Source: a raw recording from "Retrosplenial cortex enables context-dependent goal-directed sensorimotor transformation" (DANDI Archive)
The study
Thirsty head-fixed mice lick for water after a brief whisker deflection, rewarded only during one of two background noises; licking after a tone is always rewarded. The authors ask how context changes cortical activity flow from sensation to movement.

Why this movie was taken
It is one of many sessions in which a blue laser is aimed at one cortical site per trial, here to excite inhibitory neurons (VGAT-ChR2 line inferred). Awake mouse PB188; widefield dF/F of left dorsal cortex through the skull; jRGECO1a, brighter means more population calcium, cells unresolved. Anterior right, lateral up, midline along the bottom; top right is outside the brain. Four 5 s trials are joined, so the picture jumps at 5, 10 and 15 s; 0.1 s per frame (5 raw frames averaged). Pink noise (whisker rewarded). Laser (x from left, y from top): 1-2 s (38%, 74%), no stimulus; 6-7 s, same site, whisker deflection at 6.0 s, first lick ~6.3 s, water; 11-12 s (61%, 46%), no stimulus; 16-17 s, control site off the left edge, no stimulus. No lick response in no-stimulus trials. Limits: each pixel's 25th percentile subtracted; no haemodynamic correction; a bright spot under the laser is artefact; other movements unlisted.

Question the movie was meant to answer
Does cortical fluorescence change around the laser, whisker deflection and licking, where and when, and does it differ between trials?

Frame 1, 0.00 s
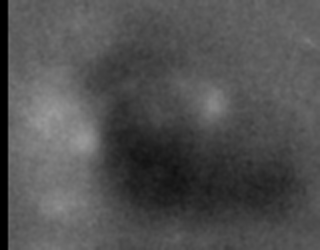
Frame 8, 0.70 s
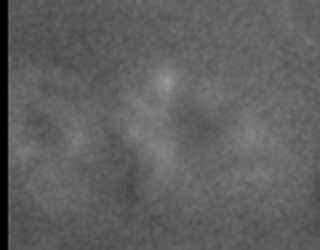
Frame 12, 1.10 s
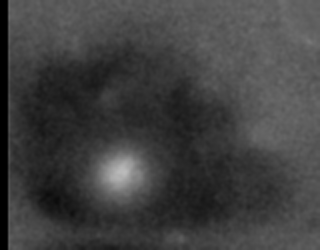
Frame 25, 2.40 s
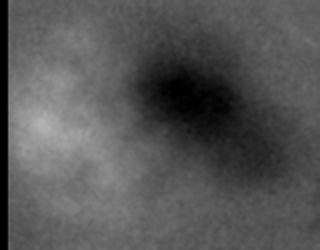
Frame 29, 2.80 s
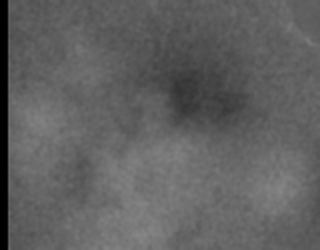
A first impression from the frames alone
Remote low-activity state is deeper than the tissue around the laser target and outlasts the light by about 0.6 s. Seen: in the first trial the deepest readable loss is in somatosensory and tongue/jaw cortex, away from the target. After offset the cortex around and behind the target refills by 2.2-2.4 s, while an oblique trough into anterolateral motor cortex persists and then escapes rapidly between 2.6 and 2.8 s. Established: GABA release driven by ChR2 should end soon after the light. Inference: posterior or retrosplenial silencing may have tipped an orofacial network into a self-sustaining low state. A coincident spontaneous state is equally possible, because the same shape appears without light at 5.0-5.1 s.

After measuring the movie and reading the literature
Mouth-area cortex stays dim after light
After one of five comparable laser pulses, the mouth-related cortex of a mouse stayed dim about half a second longer than the rest of the hemisphere; a similarly shaped but somewhat shallower dim patch also occurs without light, so a spontaneous quiet spell is the likelier explanation, but one trial cannot settle it.

The tests that would decide this come first. Repeated no-stimulus pulses at this site, matched control-site trials, face video and haemodynamic correction are not available. A depth test I could run came out against a purely spontaneous reading: none of 618 overlapping light-free windows was as low as the band at 2.2-2.6 s (-3.32%; lowest light-free -2.75%).

What is seen. In the first trial a blue laser, inferred to excite inhibitory neurons, was aimed for 1 s between parietal and retrosplenial cortex. Most of the left hemisphere dimmed. Most areas were half-way back within 0.2 s of offset, but an oblique band from tongue/jaw somatosensory to anterolateral motor cortex took until 2.6-2.8 s, while visual cortex was already bright. The claim that the band was deeper than the target cannot be measured, because the band hits the display floor and glow hides the target. Nor was it steadily silent: it came back nearly to baseline at 1.3 s with the light on, collapsed, and dipped again at 2.3 s after offset.

Did the laser make it? It followed 1 of 5 targeted no-stimulus pulses, each at a different site, and 1 of 20 pulses overall. A similar shape occurs without light in 3 episodes across 3 of 6 movies: a laser-free session of this mouse (correlation 0.92), another mouse more than a second after a control-site pulse (0.87), and 5.0 s in this movie (0.80). Those last 0.4-0.6 s, against 0.6-0.8 s here. They are shallower, and they are rare enough that a chance overlap is expected at only about 0.1 of the five relevant offsets, or 0.5 of all twenty. Two of three no-stimulus control pulses were accompanied by drops in the same band and one by a rise, so quieting during light is not proof of remote inhibition.

The pattern is thus one this cortex also makes on its own. I think it most likely (about 60%) that a spontaneous episode overlapped the end of the pulse and began from a level already lowered by inhibition. A laser-triggered self-holding state stands at about 20%, a movement-off state at about 15%. All of these causes are untested.

The source paper reports remote decreases during inhibition, averaged over whisker trials; in the passages read I found nothing on recovery after catch-trial light. The nearest paper opened, PMC6892606, describes spread beyond a millimetre and rebound excitation after offset. What is left as new is a single-trial lag, of low interest until averaged.

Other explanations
1. The laser pushed the orofacial network into (or prolonged) a self-holding low state (20%). For: contiguous with the pulse; deeper than any light-free window (0 of 618). Against: 1 trial; native-looking shape; 0 of the other 4 targeted no-stimulus pulses, though none used this site; published spiking shows rebound excitation after offset. The only same-site pulse was a whisker-lick trial with strong activation, not a clean test.
2. A movement or alert state ended, by chance or because of visible light or trial timing (15%; overlaps with the best explanation). For: the band also fell during 2 of 3 no-stimulus control-site pulses, +0.8 to -2.2% (PB189) and +1.5 to -1.7% (PB187). Against: the third rose, -0.6 to +1.9%, and none of the 3 left a trough of this depth at 0.2-0.6 s after offset. PB189 did show one at 1.1-1.4 s. Needs face video.
3. Slow indicator or blood volume (4%). Against: a rise of about 1.6% in 0.1 s at 2.7-2.8 s; neighbours with the same indicator recover 0.5 s earlier. Not corrected, so part of the depth may be vascular.
4. Processing artefact (1%): see clipping, splices and averaging in tried_and_rejected.

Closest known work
Nearest: PMC6892606 (opened, passages; Spatiotemporal constraints on optogenetic inactivation). Same: VGAT-ChR2 inhibition; loss of activity spreads over more than 1 mm. Differs: offset is followed by rebound excitation decaying over hundreds of ms, also after 1 s stimuli; spikes, not widefield. Left as new: only a single-trial lag of a distant orofacial band after offset.
PMC13313688 (opened, passages): same experiment; remote decreases during inhibition, averaged whisker trials; nothing found on the post-offset period.
PMC8457825 (opened, passages): heterogeneous off-target effects of inactivation; monkey V1, local distances.
PMC11136495 (opened, passages): spontaneous behaviour-linked ensembles across dorsal cortex of awake mice; single cells, not this trough.
PMC12632314 (search abstract only): induced ON/OFF periods in awake mice; not a remote state outlasting one pulse.

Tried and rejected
Raw-data handling: 5-frame averaging blurs timing by up to 0.1 s and cannot make a 0.5 s lag; the laser-free movie averages 0.3 s (15 frames at 100 Hz gives 0.15 s per frame), so brief deep dips there are somewhat flattened, which biases the depth comparison towards 'laser deeper'. Each pixel's 25th-percentile subtraction is a per-clip constant: it shifts absolute depth between movies and pixels but cannot create the time course. Clipping truncates depth here and in light-free lows. Splices at 5, 10 and 15 s do not touch 2.0-2.8 s but cut the 5.0 s comparison. The four-trial excerpt was not chosen by me, and the trough was picked after viewing, so rarity figures are post hoc.
Rejected: whole-frame brightness change (outside region flat). Depth at target (glow, clipping). Registration gave implausible shifts (-95, -34 px) and was discarded; small motion is neither shown nor excluded. A seesaw with visual cortex: relative r -0.07 to -0.53 but raw r +0.05 to +0.54, and subtracting a shared mean biases r negative. Circular template: repeated with the laser-free template; the trough and comparison events remain, the run being 0.6 s instead of 0.8 s. My first view that coincidence was 'not surprising' and 75% likely was lowered after a check.

